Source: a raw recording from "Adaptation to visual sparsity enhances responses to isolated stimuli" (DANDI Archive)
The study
The authors image genetically targeted neurons of the motion-vision pathways in the optic lobe of living, head-fixed Drosophila by two-photon microscopy while the fly views light and dark patterns. They ask how these neurons adapt to stimulus sparsity, that is, whether contrast changes are rare and isolated or dense.

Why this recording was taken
It is one of many, covering several cell types and flies. Here Mi1 neurons (ON-pathway medulla cells) express the calcium sensor GCaMP6f (brighter = more calcium; genotype listed as +;UASGC6f;R19F01) in a 2-7-day-old female. One plane, 930 nm excitation. Top panel: fluorescence. Bottom panel: difference from each pixel's median in the clip (grey none, white brighter, black dimmer). The clip is one minute, starting 1.9 min into a 6 min recording; 195 frames, each averaging 4 raw frames, about 0.31 s apart if the stated 13 frames/s is right (the file also gives 3). Stimuli and their times are not recorded; scale unknown; orientation may be rotated or mirrored. Background was subtracted and the images smoothed. Speckle is photon noise; paired black and white edges may be tissue motion; faint stripes may be stray stimulus light. No bleaching correction or further motion correction was applied. The clip was not chosen for its content and may be uneventful.

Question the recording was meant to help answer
How does Mi1 calcium change, where and when, while the fly views visual patterns, and does the response depend on how sparse they are?

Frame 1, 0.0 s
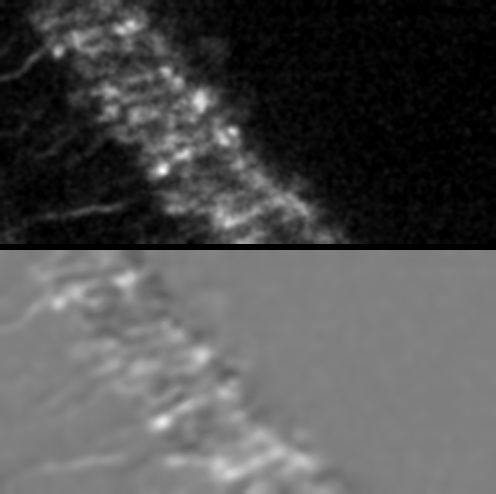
Mi1 neurons are columnar cells of the fly medulla, roughly one per visual column, so neighbouring cells form a retinotopic map of neighbouring points in space. From other work, light increments reduce glutamate release from L1, relieving inhibition of Mi1, while L3 and other inputs also contribute. Mi1 then depolarizes, calcium enters, and its cholinergic terminals in deep medulla layer M10 excite T4, the first direction-selective ON cells. GCaMP6f reports this calcium, smoothed over a few hundred milliseconds. The experiment asks whether this ON signal changes gain or timing when contrast changes are rare rather than dense.

Here the Mi1 arbors form an oblique band of neuropil, with bright varicosities, probably synaptic, joined by slender processes crossing the layer. Thin neurites leave one side; they may be axon shafts linking medulla layers or cell-body fibres, so I cannot assign the layer. The dark region opposite lacks labelled processes.

Several varicosities and strands exceed their clip median, which could mean raised calcium in some columns. However, the thin neurites are brighter too, and many bright arbors have dark flanks, so the tissue probably sits slightly displaced from its usual position. One frame cannot distinguish resting brightness from a visual response.

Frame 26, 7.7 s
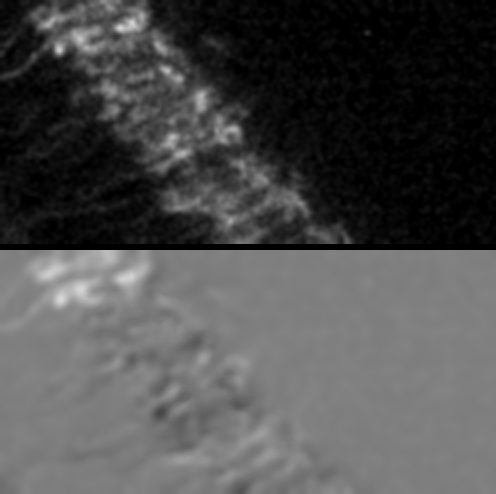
Neighbouring groups of Mi1 columns mostly raise and lower their calcium at different times, as expected if each group views a different patch of a changing pattern, but once they all rise together. Upper-middle and central arbors peak at 0.6-1.2 s, up to about 55% above their median. By 2.5 s the signal is stronger in central and lower-middle columns, where one varicosity on the neurite side peaks and then falls below its median by 5.2 s. At 4.0-4.3 s nearly every column is 35-60% up, probably under a broad light increment. The lowest columns stay high through 5.2 s as the rest fade, while the upper-end group is high at 3.7 s and again at 7.1-7.7 s, when the centre is low.

Each rise spans much of the layer's depth, and the neurites near the upper and lower groups brighten and fade roughly with them, suggesting calcium shared along the same cells. The tissue does sit off its usual position by 2-3% of the layer's thickness, enough to give paired edges, but calcium differences dominate. Local light increments probably drive the rises, with decay as drive ends, but without stimulus times neither sparsity dependence nor adaptation can be judged.

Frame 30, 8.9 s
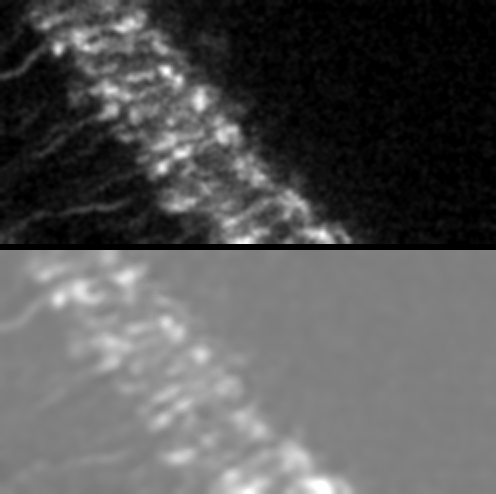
Mi1 columns along almost the whole imaged stretch raise their calcium together within about 0.6 s, for the second time in five seconds, so broad recruitment recurs between local responses. Until 8.3 s only the upper-end group was clearly high, while the lowest columns dipped below their median. By 8.6 s central and lower-middle columns were rising. At 8.9 s the upper-middle columns joined and the lowest became strongest, about 65% above their median, with varicosities bright on both sides of the layer and several neurites brighter too.

A light increment covering many columns, or several bright patches arriving close together, would probably produce this. The staggered onset hints at differences in timing between columns, but two or three frames cannot establish a travelling wave. The upper group hardly changes and the tissue stays in place, which argues against a shift as the cause. That group has been raised for about three seconds, since 6.2 s, far longer than GCaMP6f decay alone would allow, so its drive was probably continued or repeated.

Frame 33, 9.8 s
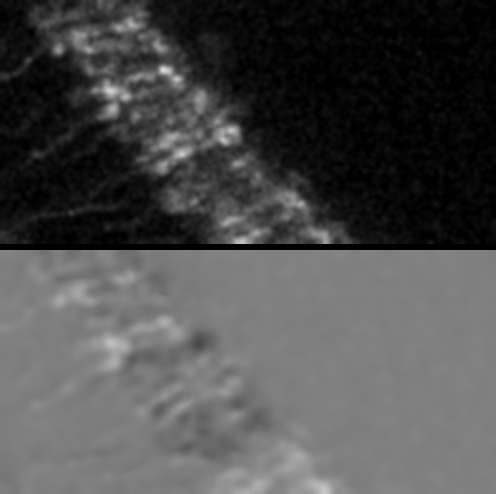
The layer-wide rise is breaking up into separate column responses, as calcium falls at different times in different Mi1 cells. At 9.2 s the upper-middle group is still climbing. Varicosities on both faces of the layer, the process joining them and a neurite leaving them brighten together, probably one Mi1 column or a close pair. Central and lower-middle columns are already fading by then; by 9.5 s parts of them drop below their median, and by 9.8 s most do. The upper-middle and lowest columns have weakened but stay above theirs.

The fall within 0.6-0.9 s probably combines loss of ON drive with calcium clearance and sensor decay. Signal below the median may mean that local light decrements restored L1's inhibition, or only that frequent activity keeps the median high. Different peak times make a focus shift a weaker explanation for the earlier rise, although fine paired edges in the centre at 9.8 s suggest slight motion. This single decay cannot reveal adaptation.

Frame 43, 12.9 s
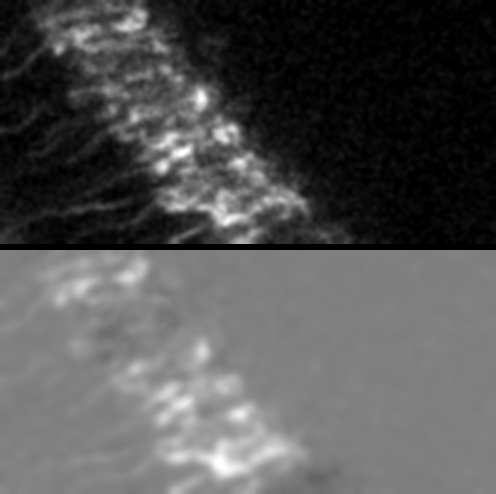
Two separate sets of Mi1 columns have become active with a quiet set between them, so the pattern of calcium has nearly reversed. The upper-middle columns hold their signal until about 10.5 s, when lower-middle columns rise briefly, and by 11.4 s most of the layer is at or below its median. The upper-end group has recovered by 12.0 s and stays high. Central columns climb modestly at 12.0-12.3 s, then they and the lower-middle columns surge by 12.9 s, with varicosities on both faces of the layer and nearby neurites brightening.

A local light increment probably relieved L1's inhibition in these columns. One outer-face varicosity, below its median at 9.8 s, is now among the brightest, so the same site swings both ways. The upper-middle columns stay low between active neighbours, which argues against a focus shift as the main cause. Their silence could mean no ON drive or reduced responsiveness; without the stimulus, I cannot separate these.

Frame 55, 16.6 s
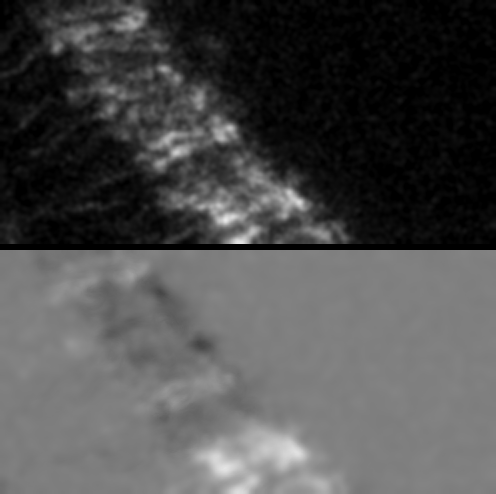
Mi1 activity has swept through the whole layer again and is now confined mainly to the lowest columns. The lower-middle response lasts through 13.5 s, fades at 14.2 s and falls to or below its median by 14.8 s, while the upper-end group strengthens. At 15.4 s nearly all columns rise, most strongly the upper-middle ones, whose varicosities light up on both faces of the layer along with nearby neurites. These columns were quiet at 12.9 s, so that silence more likely reflected absent ON drive than lost responsiveness.

Their calcium falls near the median by 16.0 s and below it by 16.6 s, with the outer-face varicosity swinging from among the brightest to the darkest. Local darkening probably restored inhibition. Meanwhile the lowest columns stay high, including end columns that were below their median at 12.9 s. Arbors look softer at 16.6 s, so slight defocus may exaggerate the dimming, but these opposite changes favour separate local drive. A thin strip across the layer has fallen to its median by 16.3 s and edges above it again at 16.6 s, so it is not simply decaying late.

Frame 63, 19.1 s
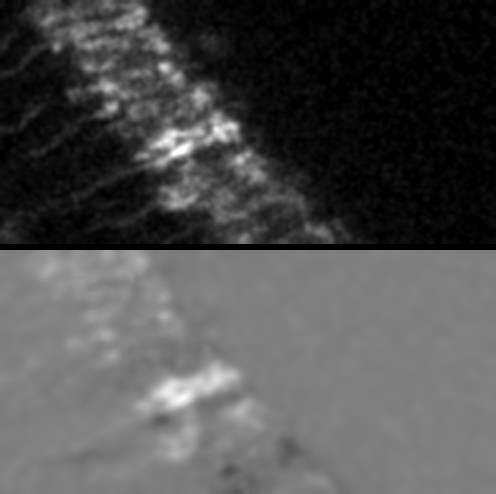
A narrow set of central Mi1 processes, probably one column or a close pair, is building a strong calcium signal largely independently of its neighbours. It climbs from about 5% above its median at 16.6 s to 55% by 18.2 s and stays near 60% through 19.1 s. Varicosities on both faces of the layer and the process between them brighten together, so calcium is probably shared along the same cells. Such sharp borders fit a small receptive field under continued or repeated ON drive, though cell-to-cell differences in gain could also contribute.

Meanwhile the lowest columns fall sharply between 16.9 and 17.5 s, reach about their median by 18.2 s and then dip partly below it. The lower-middle columns rise from 18.8 s, and the upper columns recover more broadly at 19.1 s. A dark edge beside the strip's neurite suggests slight motion, but that cannot explain the strip's growth over about two seconds. Without the stimulus, sustained drive cannot be separated from weak adaptation.

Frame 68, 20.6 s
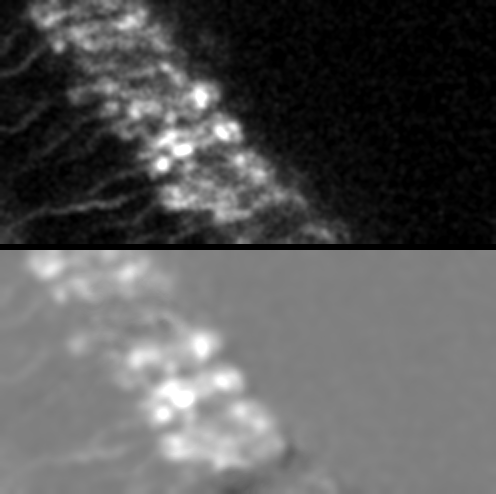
Calcium is now high across a broad central block of Mi1 columns, as cells on both sides of the isolated strip join it. The columns just above the strip were below their median at 19.4 s. They begin to rise by 19.7-20.0 s, and one of their varicosities on the face away from the neurites is among the brightest sites by 20.6 s. The lower-middle columns hold a modest rise, about 25%, until 20.3 s and then surge to about 65% within one frame. The strip, slightly weaker around 19.7-20.0 s, jumps in the same frame, which fits renewed ON drive better than slow decay alone.

An enlarging or moving bright region, or separate local increments, could recruit these neighbours. The upper-end group strengthens by 19.7 s and stays high, while the upper-middle columns rise only about 20% and part of the lowest group stays below its median, so drive probably remains local. The strip resolves into separate varicosities and the neurites sharpen, so a small plane shift may contribute.

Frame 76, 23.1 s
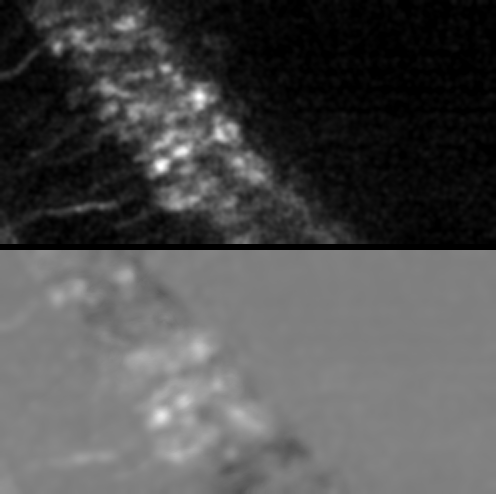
Mi1 calcium is now falling across the layer after the central columns held a high signal for about 1.5 s. The columns just above the isolated strip keep climbing to about twice their median, and their varicosities on both faces peak around 21.5 s while the strip and lower-middle columns stay high, which fits continued or repeated ON drive. The block weakens modestly by 22.2 s, then drops quickly by 23.1 s, leaving a few varicosities clearly raised.

The upper-end group fades over the same period, the upper-middle columns slip below their median and the low signal in the lowest columns spreads. Earlier declines were often staggered; this shared one could follow a widespread light decrement that restores L1's inhibition, or a switch to a different pattern, followed by calcium and sensor decay. Stray-light stripes in the unlabelled region strengthen at least twofold from 22.5 s, as the fall begins, so the display probably did change, though they cannot reveal its sign. Sharper arbors and a lower neurite now visible only as a short segment suggest that a plane shift exaggerates the dimming. Adaptation remains untestable here.

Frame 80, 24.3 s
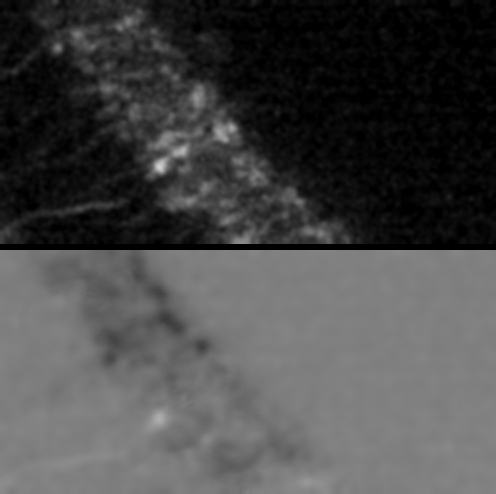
Most Mi1 columns are settling into a low-calcium state, while the columns at the lowest end respond briefly on their own. The columns just above the isolated strip lose their raised signal by 23.4 s, and by 24.3 s their outer-face varicosity is clearly below its median. The upper-middle columns stay low and the upper-end group joins them, each over 40% below median, while the lower-middle columns fade more slowly. Loss of ON drive, perhaps with local darkening restoring L1's inhibition, would explain this. The stray-light stripes remain stronger than before 22.5 s, so the columns are probably now under a changed stimulus rather than pausing within the old one.

The lowest-end columns instead rise at 23.7 s and weaken by 24.3 s, so a uniform light decrement cannot explain everything. The lower neurite is again visible over a longer stretch as the dimming continues, making a plane shift a weaker explanation for the later decline. One neurite-side varicosity of the strip remains raised though fading; residual drive or slow local calcium clearance could sustain it, but neither demonstrates adaptation.

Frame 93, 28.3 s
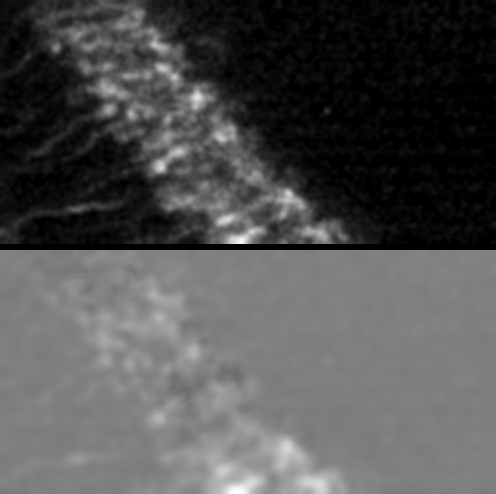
The same upper-middle Mi1 columns respond twice, at 25.5 and 27.4 s, before activity shifts to the lowest columns. Each time, their varicosities brighten on both faces of the layer, together with the process between them and a neurite leaving them, so the same cells probably respond. By 26.5 s they have fallen near their median while every other group is about 30-40% below its own, which favours renewed ON drive over one slow decay.

The second response, already strong at 27.1 s, is the larger, reaching about 50% above median against 26%. There is thus no loss of responsiveness between them, but unknown stimulus contrast prevents a test of adaptation. The lowest columns, low from 25.5 to 26.8 s, return to their median at 27.4 s and reach about 60% above it by 28.3 s, as the upper response weakens and spreads. Parts of the centre stay low, arguing against a focus shift alone. The isolated strip's neurite-side varicosity falls to about its median by 26.5 s and then recovers, so slow clearance cannot explain its whole course.

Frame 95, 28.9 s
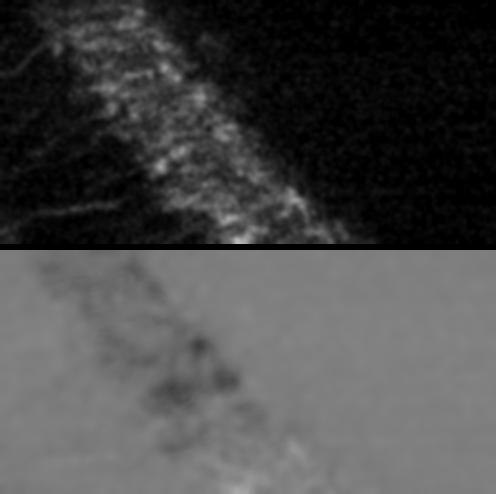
Mi1 columns across nearly the whole layer lose their calcium signal within about 0.6 s, leaving only the lowest ones slightly raised. The upper-middle columns fade first: by 28.6 s their signal is modest and the centre lies near its median, while the lowest columns are still strong. By 28.9 s the upper and central columns are below median, and the lowest have lost most of their rise.

A light decrement over many columns, or loss of ON drive at nearly the same time, would probably restore L1's inhibition, with calcium clearance and sensor decay setting the speed. The lowest columns may stay up because they started highest, or because some drive remains.

The deepest deficits lie in varicosities on both faces of the central layer. One outer-face site goes from bright to among the darkest, so its low signal is not fixed. The dimming is smooth, without clear paired edges, which argues against sideways motion, though slight defocus could add to it.

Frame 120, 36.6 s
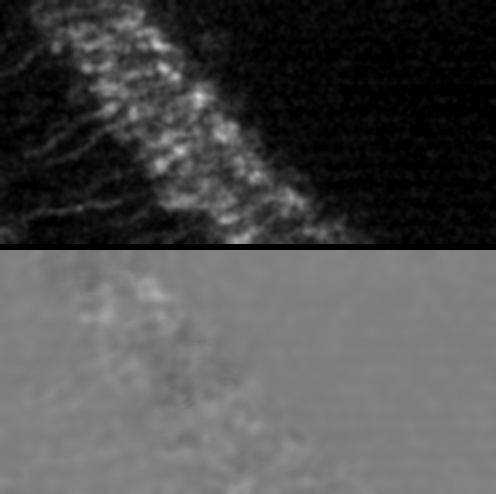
Mi1 columns now rise and fall largely in step, and the main event is a sudden drop of the whole layer. The upper-middle columns recover from the shared low state and respond at 30.5-31.7 s and again at 35.4-35.7 s, each time about 30% above their median, with varicosities brightening on both faces of the layer. Between these, at 32.9 s, every group and the neurites fall together to at least a third below median, then regain most of it within 0.6 s. A brief light decrement over many columns could restore L1's inhibition this way; the arbors keep their place, so displacement is unlikely.

The active groups still differ. At 31.1-31.4 s the upper-end and lowest columns rise a little too, while the centre stays low. At 35.4 s the upper end remains near its median, and the response reaches an outer-face varicosity that was among the darkest at 28.9 s. A bright region of different extent or position would probably recruit these different neighbours. By 36.6 s modest rises remain mainly in columns nearer the upper end.

The repeated responses are of similar size, so there is no obvious loss of responsiveness, but without the stimulus adaptation remains untestable.

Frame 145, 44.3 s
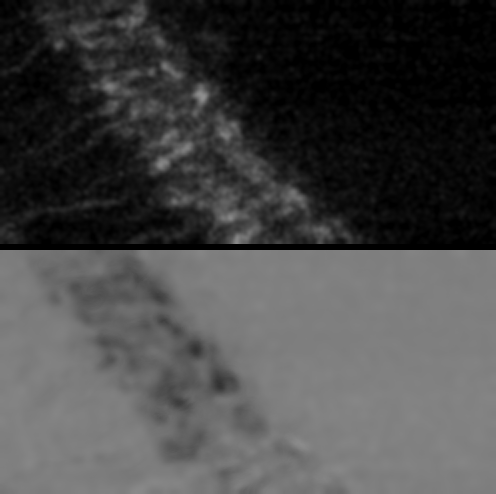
Mi1 columns go through two more shared but uneven rises, then sink into the longest low-calcium state seen so far. At 37.5-37.8 s all groups are above their median, the upper-middle and lowest most, up to about 40%; by 39.1 s the upper end has dropped below its median while the lowest stay modestly up. From 39.7 to 40.9 s an upper group and the central columns, low at 36.6 s, lead another rise in which every group takes part, and varicosities brighten on both faces of the layer. A changing pattern that covers many columns at once would explain these partners better than isolated bright patches.

The signal is mostly near or below median by 41.8 s, about 20-30% below by 43.1 s and lower still, 34-46% in all but the lowest columns, at 44.3 s. GCaMP6f decays within a few hundred milliseconds in other work, so deepening over more than a second suggests continued or further darkening rather than sensor decay alone. Softer arbors and fainter neurites mean defocus probably exaggerates it, with slight motion at 43.1 s. The lowest columns sink less, to about 17% below median, so drive there probably differs. Adaptation remains untestable.

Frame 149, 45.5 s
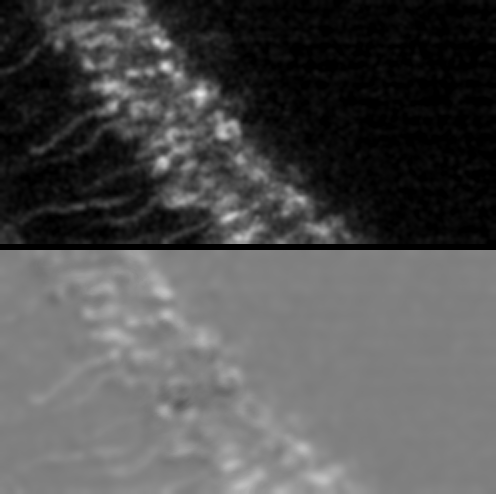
Mi1 columns leave the shared low state almost together: along nearly the whole layer they move from at or below their median to above it within the last 0.3 s. Until then the low state persists. The central varicosities on both faces are still among the darkest at 44.9 s, and the upper columns recover only slightly by 45.2 s. At 45.5 s the upper, upper-middle and lowest columns are all raised, while a small central patch stays partly below its median.

A light increment covering many columns would probably drive such an abrupt, shared rise, and faint stripes in the unlabelled region may mark stimulus light. The central patch could have received less ON drive, or be starting from a deeper low. However, arbors and neurites sharpen throughout, including neurites beside the patch, so a return to focus probably inflates the rise. This also strengthens the view that defocus deepened the low state at 44.3 s. The rise therefore cannot be used to measure gain after a quiet period.

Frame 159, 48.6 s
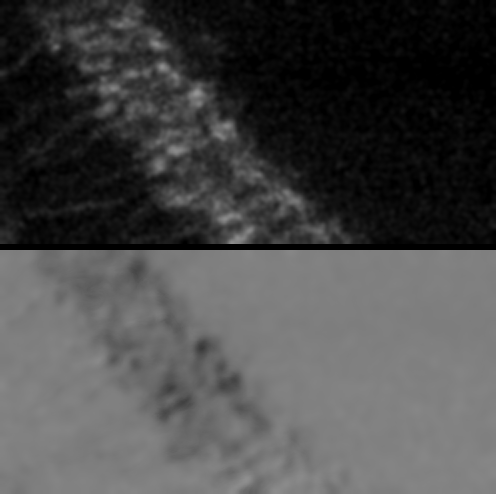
The shared rise at 45.5 s is fleeting, and Mi1 activity then narrows to what is probably one column or a close pair, spreads across the layer, contracts to the lowest columns and collapses. By 45.8 s most columns are back below their median. At 46.5 s an upper-middle strip stands out, with varicosities on both faces, the process crossing the layer and a neurite all bright, while the upper end is at about its median. This sharp border fits a small receptive field under local ON drive and cannot come from refocusing alone.

By 47.1 s the upper, upper-middle and lowest columns are high, and even the central patch, low until then, rises modestly, so it can still respond. By 47.7 s the centre is below median again and the upper columns have faded, but the lowest stay strong through 48.0 s, probably under continued or repeated drive.

At 48.6 s most columns are well below median and the lowest near theirs. Widespread darkening could restore L1's inhibition, but softer arbors, fainter neurites and paired edges mean defocus and motion exaggerate the drop, so its size cannot be read as calcium.

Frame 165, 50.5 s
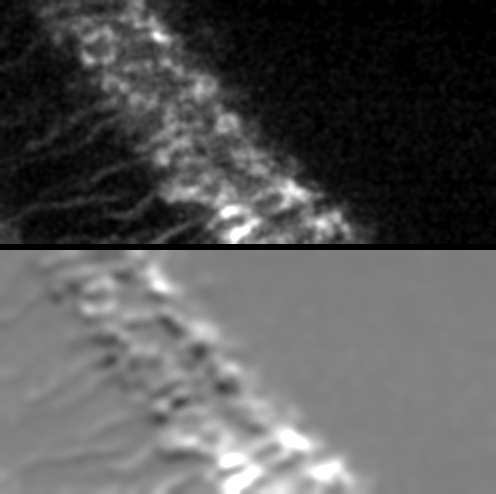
The lowest Mi1 columns emerge first from the shared low state and build one of their strongest calcium signals so far, while most other columns stay low. The low state persists through 49.2 s. The lower columns then return to about their median by 49.5 s, and the lowest climb steadily to 50.5 s, with varicosities brightening on both faces of the layer along with nearby neurites. A rise lasting about a second fits continued or repeated local ON drive, summed by slow calcium and sensor decay, better than one brief increment.

The upper columns remain mostly low until 50.2 s, then brighten within one frame, most clearly at an upper-end outer-face varicosity, so their drive probably arrives later. The tissue has also shifted: central varicosities and neurites carry paired edges, so their differences cannot be read as calcium. Displacement and sharper focus may enlarge the lowest columns' rise, but hardly explain their selective brightening. Whether the preceding quiet increased their gain remains untestable.

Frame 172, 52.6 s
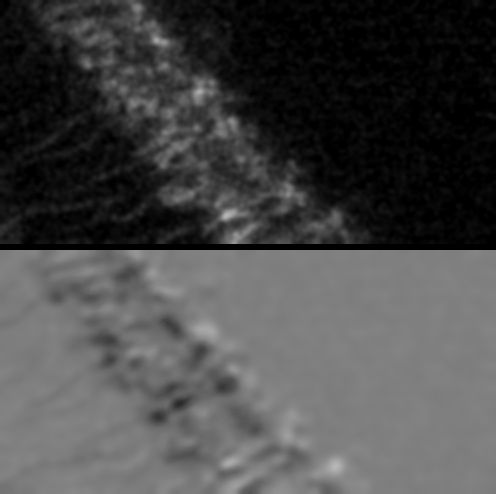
Mi1 activity passes from the lowest columns to the upper and central ones, then drops across the whole layer. The upper columns' brightening at 50.5 s is brief: they are below median by 51.1 s, while the lowest columns lose about half their rise but stay clearly raised. By 51.7 s the upper, upper-middle and central columns are up on both faces of the layer, along with a neurite beside them, probably under a new light increment. The opposite change in the lowest columns argues against refocusing alone.

The response lasts longest, through 52.3 s, in the columns just above the isolated strip, once the tissue shift is allowed for. The lowest columns fall quickly at first and then hold at about 40-50% above median until 52.3 s, which fits a strong response followed by continued or repeated drive better than one slow decay. The drop by 52.6 s takes only about 0.3 s and includes them. Local darkening could restore L1's inhibition, but fainter neurites and persistent paired edges mean defocus and displacement probably exaggerate it. The darkest central sites recur where they were at 51.1 s, so they partly reflect tissue position, not calcium.

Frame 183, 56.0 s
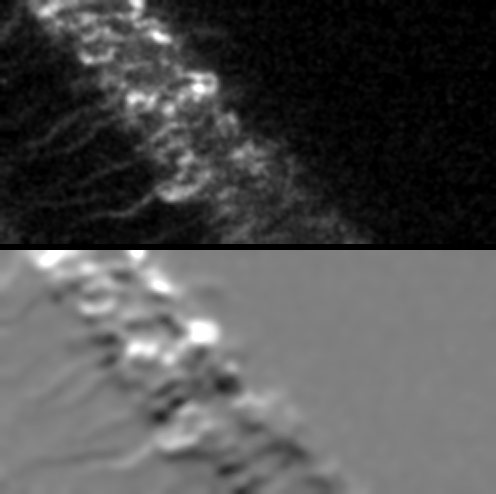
Mi1 columns respond one group after another along the layer, ending with one sharply bounded response, probably from one column or a close pair. A shared low at 52.9-53.2 s comes first. Columns at the extreme upper end then rise from 53.5 s, and lower-middle columns with the neurite leaving them brighten by 53.8 s and partly fade. The rest of the upper-end group joins at 54.2 s, is strong on both faces of the layer by 54.8 s and stays high, which fits continued or repeated ON drive. The stray-light stripes in the unlabelled region fall back to their weak level after 52.6 s, so the display has probably changed again, as columns return to separate responses.

Between 55.4 and 56.0 s, varicosities on both faces and the process joining them brighten abruptly in the columns just above the isolated strip, the same ones that peaked at 21.5 s, while their neighbours barely change. Calcium is probably shared within those cells under a small local light increment; a plane shift would hardly select them alone.

The lowest columns lose their rise by 53.2 s and then look blurred, so lost focus may hide activity there. Dark sites beside the bright columns keep their positions throughout, supporting lasting tissue displacement rather than inhibition, and leaving gain and adaptation untestable.

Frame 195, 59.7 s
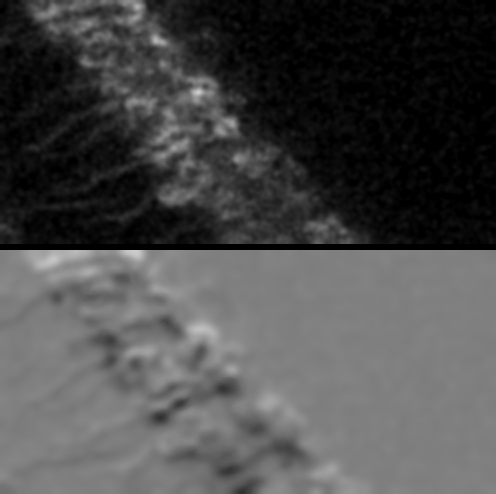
Two nearby Mi1 groups on either side of the isolated strip peak out of step, then activity across most of the layer subsides. The column or close pair just above the strip fades by 57.2 s, recovers partly at 57.8-58.8 s and is at its median from 59.1 s. Its varicosities on both faces of the layer follow this course together, so calcium is probably still shared within the same cells, and the rebound fits renewed local ON drive rather than one slow decay.

The lower-middle columns do the opposite: they are strongest at 57.2-57.5 s, then lose their signal between 57.8 and 58.5 s together with the neurite leaving them. These opposite changes argue against focus as the main cause. The weaker second peak above the strip could reflect lower contrast, incomplete sampling or adaptation, which this clip cannot separate.

The extreme upper-end columns decline too, but end still more than twice as bright as in the shared low at 53.2 s. At the lowest end, an outer-face varicosity rises modestly by 59.1 s, so some activity there remains detectable despite the blur. The dark central sites hardly move or change, again favouring lasting displacement over inhibition.

